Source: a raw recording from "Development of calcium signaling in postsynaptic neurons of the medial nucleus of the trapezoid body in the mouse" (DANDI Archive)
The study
The MNTB is a relay of glycinergic neurons in the auditory brainstem, each driven by a giant glutamatergic synapse, the calyx of Held. The authors imaged calcium in brainstem slices from mice aged one day to three weeks, spanning hearing onset (about day 12), while giving receptor agonists or trains of electrical stimuli.

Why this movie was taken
It is one of many recordings made to compare ages and receptors, not chosen for what it shows. DHPG, an agonist of group I metabotropic glutamate receptors, was applied to a slice from a female mouse at postnatal day 21. Widefield GCaMP fluorescence (brighter as calcium rises). Left: fluorescence, fixed contrast, no bleaching correction. Right: dF/F against each pixel's first 40 s, with a rough linear bleaching correction; black -4.5%, dark grey no change, white +13.6%. The clip covers 0 to 594.9 s in 100 frames, about 6 s apart (every second raw frame, pixels binned 4x4). Drug time and dose, and scale, are not recorded. Motion is not corrected: paired light and dark edges suggest tissue movement, slowly darkening cells may be bleaching, and bands or uniform shifts may be optical.

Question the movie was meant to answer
Does calcium in MNTB neurons change at this age when DHPG is applied, and if so, when and in which cells?

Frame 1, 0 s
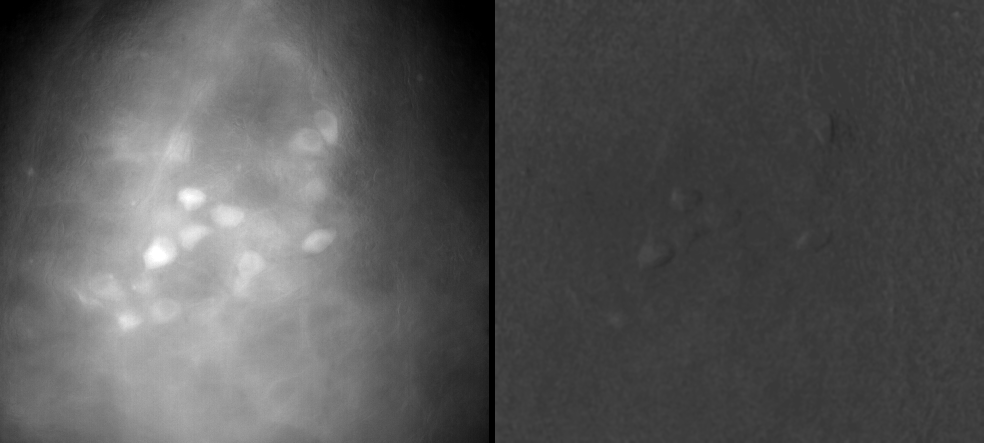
MNTB principal neurons are glycinergic relay cells, each driven at the soma by one calyx of Held, and they turn excitation from the opposite cochlear nucleus into precisely timed inhibition for other auditory brainstem nuclei. About fifteen compact, rounded or oval somata express enough GCaMP to stand out here, with a diffuse glow around them that probably comes from neuropil and out-of-focus cells.

Calcium in these neurons can enter through glutamate receptors and voltage-gated channels, or leave internal stores. DHPG tests the latter route most directly: group I mGluRs generally couple through Gq and phospholipase C to IP3, which releases calcium from the endoplasmic reticulum, and they can also depolarise neurons. At P21, over a week after hearing onset, fast AMPA transmission dominates the mature synapse, so the question is whether the mGluR pathway still moves somatic calcium.

The neurons appear to be at rest: dF/F is near zero across the field, and the faint paired light and dark rims on a few somata fit slight tissue movement rather than calcium signals. This frame belongs to its own baseline, so that flatness is partly built in. The brightest somata may simply hold more indicator, so brightness alone does not reveal higher resting calcium.

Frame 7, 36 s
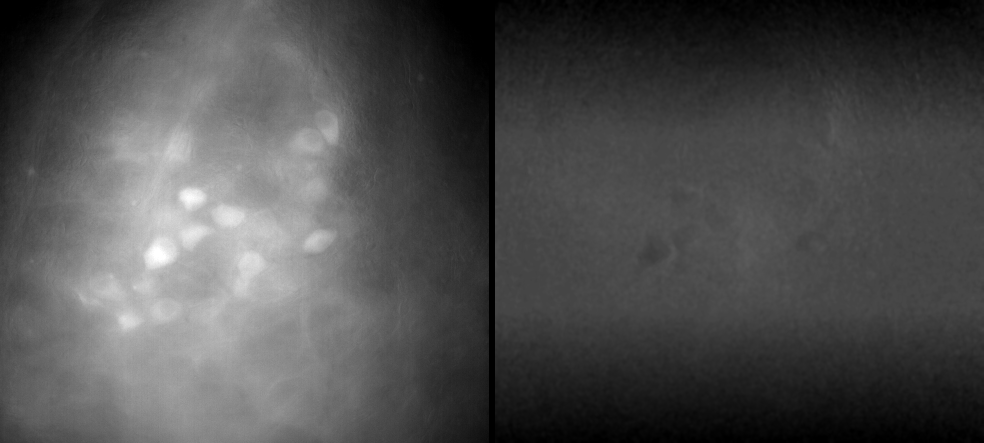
The principal neurons still show no calcium rise: no soma brightens as a whole, as it would if stores were releasing calcium or channels had opened. The brightest soma stays close to its own baseline while the tissue around it brightens, so by 36 s its centre lags its surroundings by a little under 1%. With a light crescent now along one edge of that soma, this probably reflects bleaching and slight tissue drift rather than calcium being pumped out. The oval soma on the far side of the cluster largely follows the tissue.

The labelled region has become brighter by 30 to 36 s, by roughly 1%. Neuropil could respond first, because dendrites, calyces or glia there may carry group I mGluRs, but the nearly unlabelled edges of the field also brighten, by about half as much, so a lamp shift or the bleaching correction could explain at least part of it. The dark bands across the top and bottom come and go between frames and span the whole width, so they are optical. The interval also lies inside the baseline window, which would mute any slow early rise.

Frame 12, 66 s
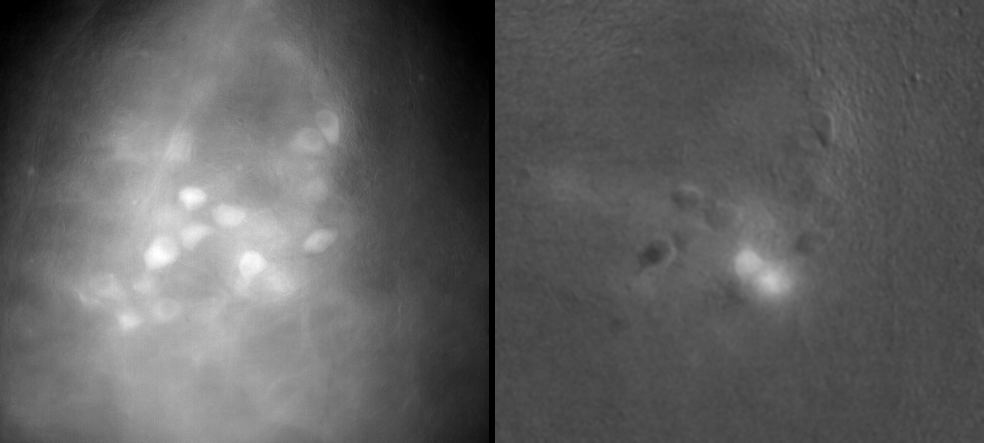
Two neighbouring cells raise their calcium abruptly between 36 and 42 s and hold it to 66 s, the first convincing response here. The deeper or out-of-focus cell, barely visible at rest, is already near its plateau at 42 s. The sharper soma beside it is only slightly behind: it seems more than halfway up at 42 s and reaches its level by 48 s. Each brightens as a whole, by roughly 8 to 10%, which tissue drift would not produce; the blurred halo is probably scattered light.

A step held for at least 24 s outlasts a single brief transient. It would suit mGluR-driven store release followed by calcium entry, or sustained depolarisation and firing, but with no recorded drug time it could also be spontaneous. The near-synchrony might reflect shared exposure to drug or a common input; coupling is only a guess.

The in-focus principal neurons show no comparable rise: they follow the slow brightening of the whole field, or lag it in the case of the brightest soma. Beside that soma a dim cell is about 1% above its surroundings from 54 s, too little yet to call a response, so the clear rise is so far restricted to the pair.

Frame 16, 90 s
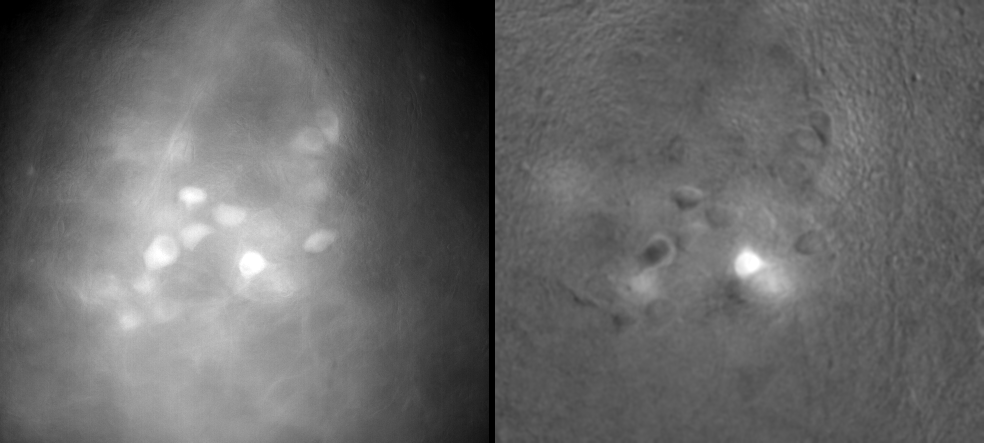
The responding pair now diverges. Calcium in the sharper soma climbs steadily from 66 to 90 s, reaching near the top of the dF/F range (around 13%), while its deeper neighbour, past its peak, fades to a weaker, still raised level. Each cell therefore seems to set its own balance: continued release, entry or firing in one, and pumping into the ER or out of the cell overtaking a waning supply in the other. This weakens the idea of tight coupling or a common input driving both.

A third cell, the dim soma beside the brightest one, now clearly joins from about 72 s and brightens gradually, to about 5% above where it started relative to the surrounding tissue by 90 s. Slow, staggered recruitment would fit an agonist washing in and cells differing in mGluR signalling, but the drug time is unknown.

Growing texture and rims across the slice indicate increasing drift or focus change, although a gradual rise confined to one soma is not explained by that alone. Most other principal neurons only follow the slow brightening of the field, and the brightest soma lags behind it.

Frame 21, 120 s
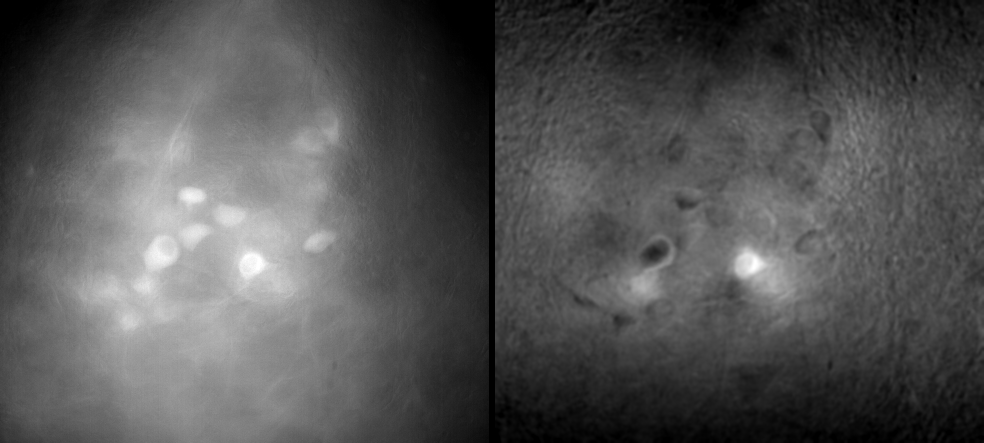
Calcium in the strongest responder passes its peak at about 96 to 108 s and then falls slowly. By 120 s its soma is below the ceiling of the dF/F range but still far above baseline. Extrusion and ER uptake now probably outpace a weakening supply, whether from emptying stores, mGluR desensitisation or less firing. Its deeper neighbour also remains raised, with little further decline.

The third cell completes its own rise, climbing to a peak at 102 s roughly 9% above the surrounding tissue and then easing back only slightly. Beside it, on the side away from the pair, a diffuse, probably out-of-focus cell or patch of neuropil shows a different pattern. It brightens by about 5% within one 6 s step at the same 102 s, loses a quarter of that by 108 s and more than half by 114 to 120 s. This looks like a single release event or a brief burst of firing, unlike the sustained rises. Because the two signals peak in the same frame, a shared trigger is possible, although some blurred light overlaps.

Most sharply focused somata still do not respond; the deepening dark centre and light rim of the brightest one fit bleaching and drift, and the broad dark bands at 120 s are optical.

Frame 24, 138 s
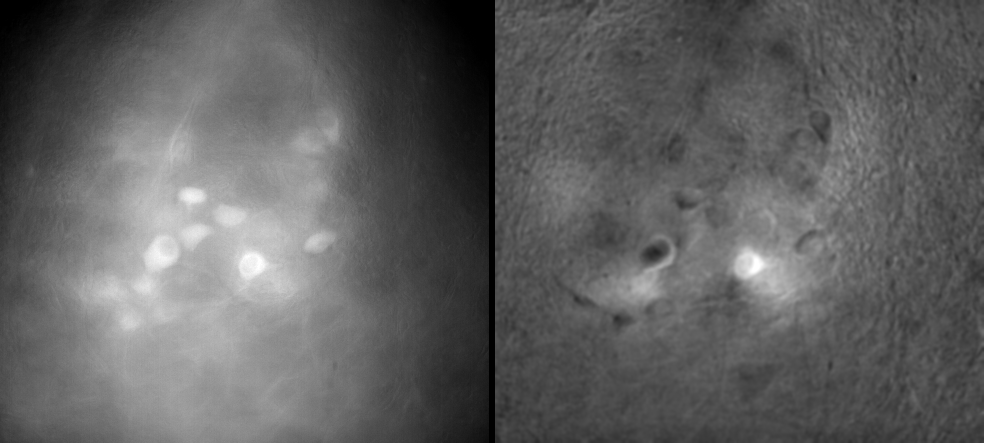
Calcium in the responding pair is now close to a plateau rather than recovering quickly. The strongest soma declines only slightly between 120 and 138 s, and its deeper neighbour stays modestly raised. More than 90 s after onset, one discharge of the ER stores would probably have been largely cleared, so continued calcium entry, repeated release or ongoing firing is more likely to be sustaining the level. The sharper soma's dF/F now shows a slightly dimmer centre inside a brighter rim, perhaps because the nucleus contains less indicator or responds less, although focus drift could add to this.

Beside the third cell, the diffuse patch that flashed at 102 s seems to brighten again, weakly, by 132 to 138 s. It may be a second, slower rise in an out-of-focus cell or neuropil, but it is only a few percent at most.

The remaining sharply focused somata show no whole-cell rise. The alternating dark bands are optical, so the brighter surroundings at 138 s are not tissue-wide recruitment.

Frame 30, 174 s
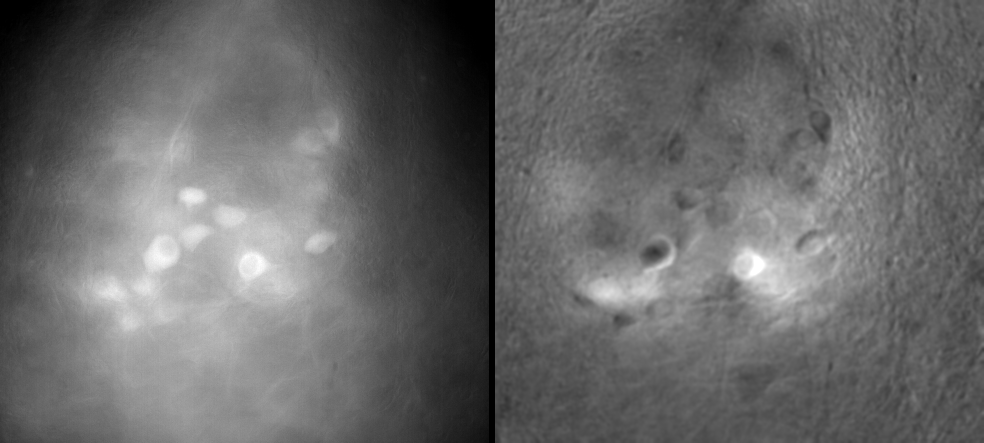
Another cell now mounts a sustained calcium rise: the blurred one beyond the third cell, where a single flash appeared at 102 s. Its weak second rise, just visible at 138 s, continues without a pause: it climbs in steps of about 1% per frame, from some 4% above the surrounding tissue at 138 s to nearly 10% at 168 to 174 s, and the cell now stands out in raw fluorescence too. Most of this climb precedes the brightening of the whole field from about 168 s, so optical change does not explain it. The 102 s flash may have been an early, isolated release or burst before a steadier supply took hold, although overlapping neuropil could have produced it.

Its sustained rise began roughly a minute and a half after the pair's, which again suggests cell-by-cell recruitment, perhaps through differing depth, drug access or mGluR signalling. In the pair, the sharper soma loses about 2%, its dimmer centre still inside a bright rim, while its deeper neighbour holds level, which supports ongoing supply there. The other sharply focused somata remain without a whole-cell rise.

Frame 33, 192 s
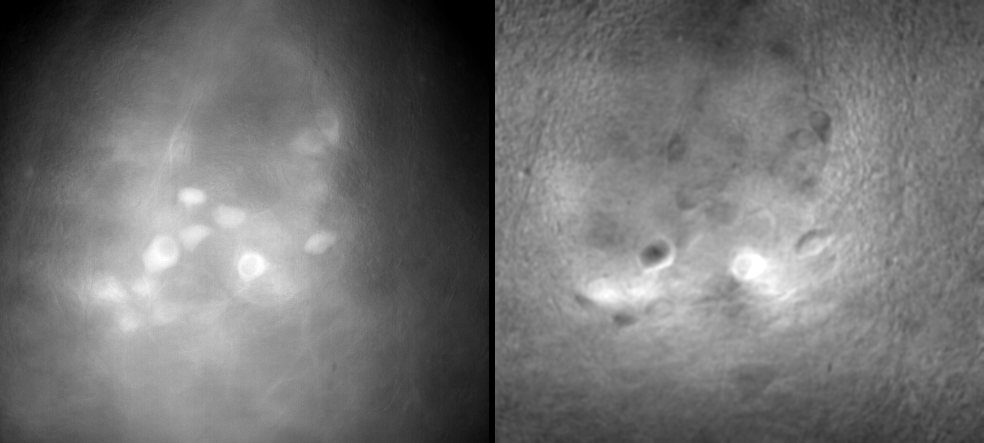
Calcium in the late responder stops climbing and settles into a raised plateau. From 174 to 192 s the cell stays nearly 10% above the surrounding tissue, with only a small dip around 186 s when the tissue shifts. Like the original pair, it holds its calcium up after its rise, so release or entry now roughly balances pumping. The third cell beside it also keeps a level signal: both brighten at 192 s because the whole field does, and their blurred light overlaps.

The original pair also remains raised, now about 150 s after onset, which favours continuing supply over a single emptying of the stores, although the sharper soma keeps losing ground slowly.

The broader brightening at 192 s reaches tissue without labelled cells and is probably optical, while the sharper dark and light edges at 186 s fit a brief tissue shift. The tissue between the third cell and the pair nevertheless gains about 1.5% more than the field in that step, too little so far to call a response. No sharply focused soma joins.

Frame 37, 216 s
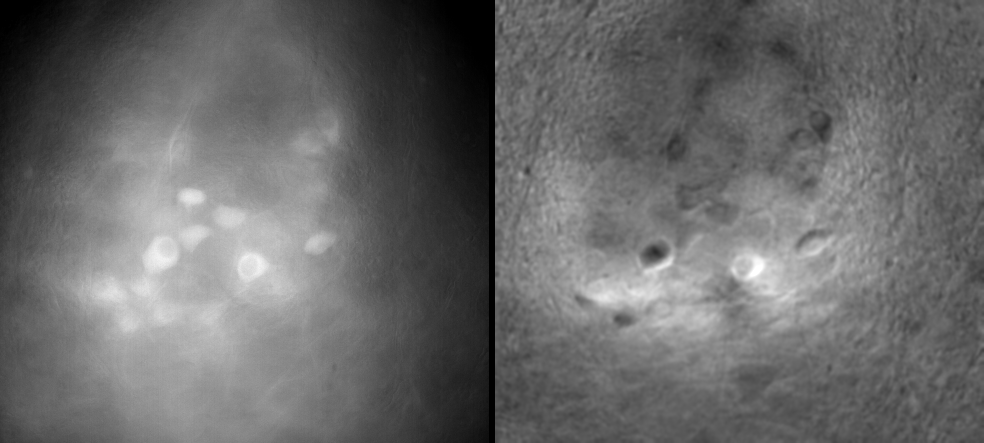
Calcium now rises in the gap between the third cell and the original pair. A blurred cell or patch there, nearer the pair, gains about 4% relative to the surrounding tissue between 192 and 216 s, and brightens outright while almost everything else dims. A dim soma beside it, closer to the third cell, starts a slower rise of about 2%. Over two and a half minutes after the pair's onset, new cells are therefore still being recruited, one at a time. The gradual slope suits a supply that builds over tens of seconds, whether release from stores, entry or mounting activity, more than a single discharge.

The late responder keeps its plateau: it fades from 198 s, but no faster than unlabelled tissue and the non-responders, so this is the field dimming again rather than clearance overtaking supply. The third cell also holds.

In the original pair, the sharper soma continues to decline, losing about 2% more than the field, while its deeper neighbour falls less. Its dimmer centre contrasts more with its rim, although focus drift may contribute. The other sharply focused somata show no rise; their darkening combines bleaching and the field-wide dimming.

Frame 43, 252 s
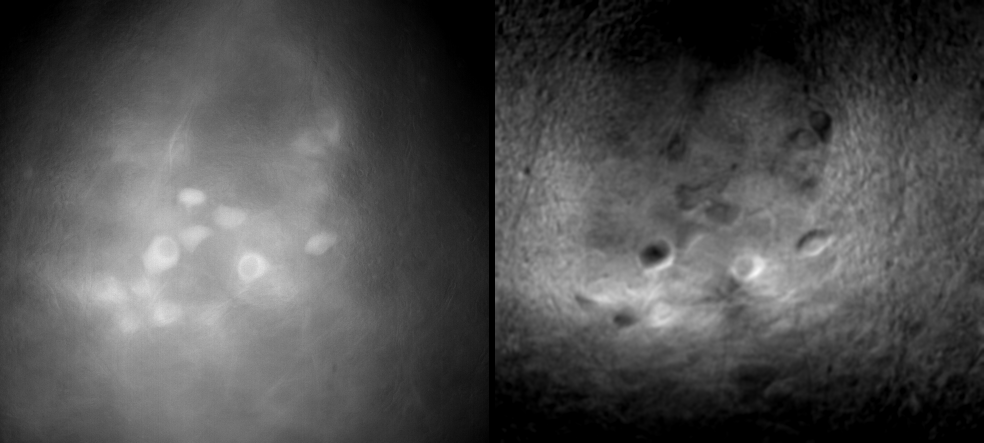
The compact soma in the gap between the third cell and the original pair carries its calcium steadily upward. From 216 to 252 s it climbs from about 5% to 9% above the surrounding tissue, and it now stands out in both raw fluorescence and dF/F, even though the optical bands darken much of the field in the last frame. A rise spread over more than 30 s is not a brief burst; it resembles the slow climbs of the third cell and the late responder, and again fits cell-by-cell recruitment, though without a drug time it could be spontaneous. The blurred patch beside it, nearer the pair, stops rising at about 228 s and then eases, so the two signals run separate courses.

The late responder and third cell remain clearly raised, declining little. The sharper soma of the pair keeps losing calcium and is now the weaker of the two, its centre only modestly above its surroundings, while the side facing its neighbour stays bright. Supply there is probably waning but not gone; drift may exaggerate the asymmetry, since other somata show light rims on the same side. The other sharply focused somata remain without a rise.

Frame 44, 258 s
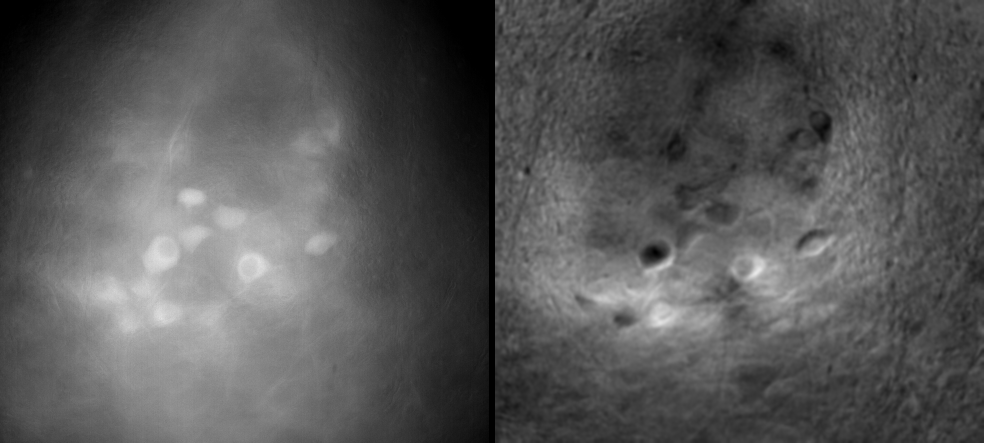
Calcium in the gap soma holds at the top of its slow climb. Over these 6 s the whole field dims by about 1%, but this compact cell does not, so it now stands roughly 10% above the surrounding tissue and is the brightest soma in dF/F. It is still being supplied, presumably by continuing release or entry. It is a different cell from the third one, which lies beside the brightest soma and dims with the field. The blurred patch on the gap soma's other side, toward the pair, also holds its lower level relative to the tissue.

The sharper soma of the pair keeps its bright side and dimmer centre, with no new step in either cell. The brightest soma and the other in-focus non-responders still show dark interiors and light rims, which fit bleaching and drift. The tissue below the cluster lightens broadly, without cell outlines, as the optical band there lifts.

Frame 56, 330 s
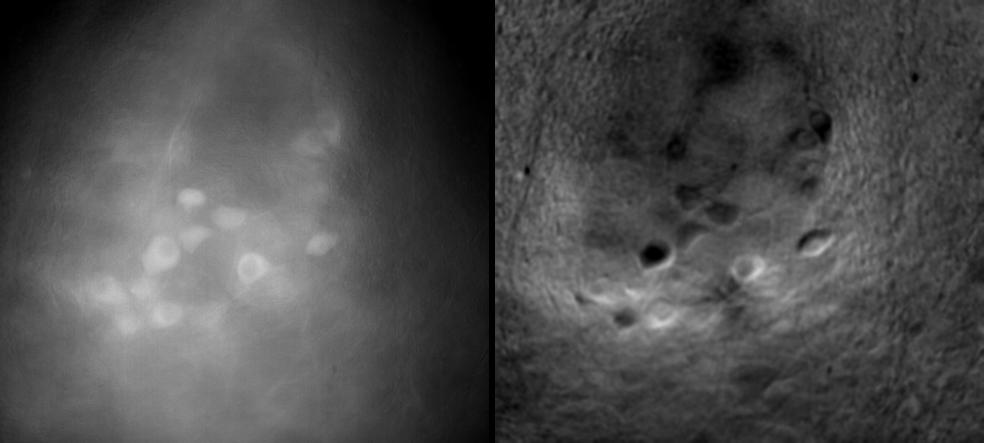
The responding cells are slowly clearing calcium, and no new soma joins between 258 and 330 s. The gap soma holds its plateau of about 10% above the surrounding tissue until about 280 s, then eases to roughly 7% by 330 s and shows a paler rim around a duller centre. Its response has therefore lasted well over a minute, which excludes a brief release and implies continuing supply. The late responder, the third cell and the deeper cell of the pair decline by only about 1%. The sharper soma fades furthest: by 330 s its centre is close to the surrounding tissue, while the side facing its neighbour stays bright.

None of these declines has a sharp step, as expected if a waning supply (less mGluR signalling, entry or firing) slowly loses ground to pumping, though bleaching and focus drift probably contribute. The cells are not returning together, just as they did not start together.

The brightest soma darkens steadily, as do other non-responders, which fits indicator bleaching rather than calcium falling below rest. The dimming above and below the cluster at 282 s reverses by the next frame and is optical.

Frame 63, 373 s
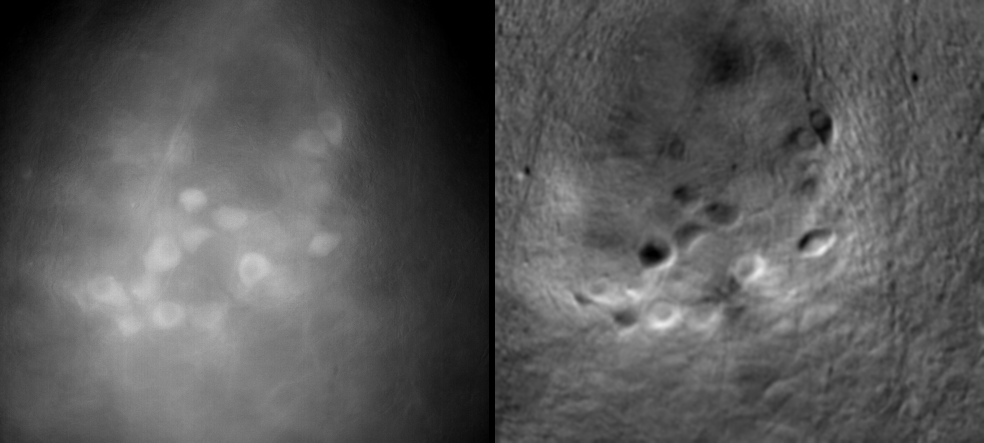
The principal neurons show no clear new calcium response over this interval. From 330 to 367 s the earlier responders stay nearly level relative to nearby tissue: the sharper soma of the original pair keeps its bright side and dull centre, and the gap soma, still easing slightly, keeps its pale rim. Some supply may still be balancing clearance there. The dip around 343 s and the later lightening span the whole field, so they are optical.

At 373 s, the late responder and the blurred patch between the gap soma and the pair suddenly gain definition, each as a pale ring around a duller centre. Their outlines also sharpen in raw fluorescence, while several non-responders change shape or contrast in the same step, and the tissue jumps sideways at that moment by more than its drift over the preceding minute. A shift in focus or tissue position therefore explains this better than synchronous release, although a small calcium rise could be hidden within it. The second ring does show that the patch that brightened from 192 to 228 s contains a real soma.

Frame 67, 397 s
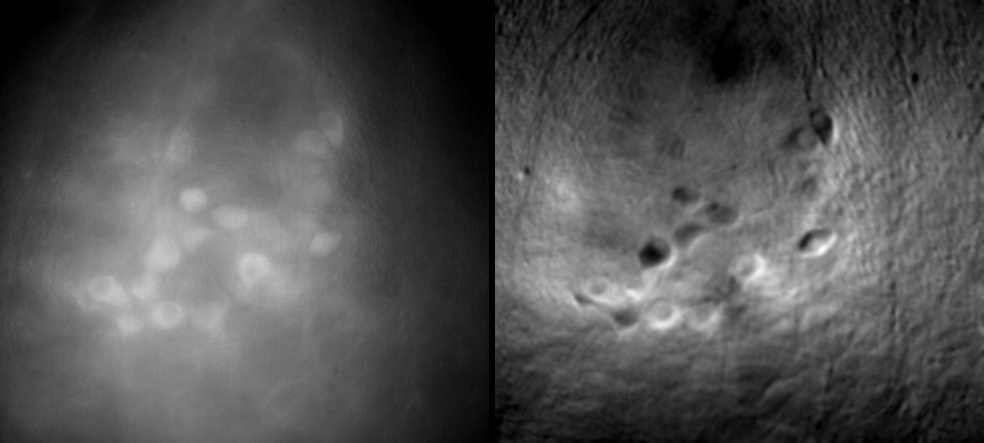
The principal neurons show no new calcium response between 373 and 397 s, and none of the earlier responders changes by more than the frame-to-frame shifts of the whole field. The sharper soma of the original pair keeps its bright side and dull centre, and the gap soma keeps its pale rim. If these patterns still contain calcium signal, supply and clearance are close to balance. By now, though, drift and uneven bleaching could account for much of what remains.

The ring between the gap soma and the pair and the outline of the late responder, both of which appeared suddenly at 373 s, persist almost unchanged for 24 s. A brief shared release would probably have begun to fade, so this steadiness further favours a lasting shift in focus or position, although it cannot exclude a small sustained rise.

The non-responders stay dark-centred with light rims. The alternating darkening above and below the cluster crosses cells and unlabelled tissue alike, so it is optical.

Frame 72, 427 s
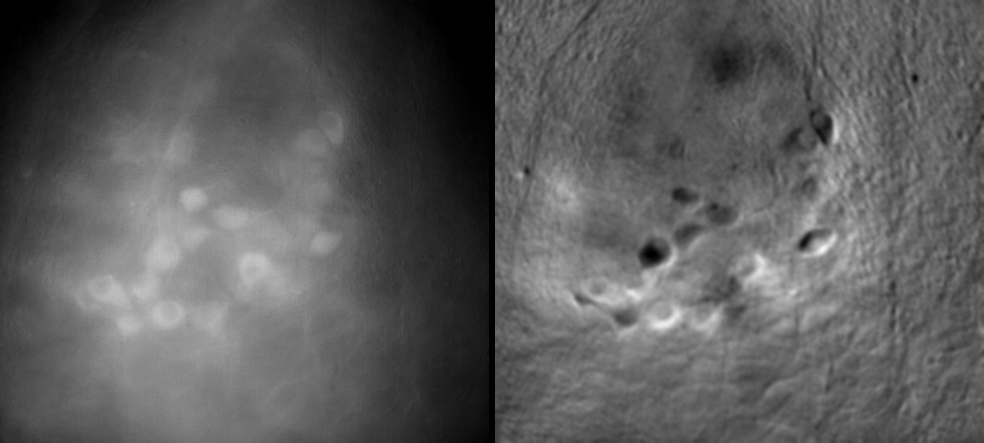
The principal neurons hold steady from 397 to 427 s: no soma starts a new calcium rise, and none of the earlier responders clearly loses or gains signal relative to adjacent tissue. The sharper soma of the original pair keeps its bright side and dull centre, and the gap soma keeps its pale rim. Any calcium still raised there would need a slow supply that nearly matches pumping. A fixed edge pattern from drift would look the same, so these cells may equally be back near rest.

The second ring, between the gap soma and the pair, has now lasted 54 s without fading, further evidence that a lasting focus or position shift made it visible at 373 s, not a brief release.

The non-responders, including the brightest soma, keep their dark interiors. The tissue above and below the cluster lightens at 409 s, darkens at 421 s and lightens again at 427 s, across cells and unlabelled tissue together, so this is optical rather than a network-wide calcium signal.

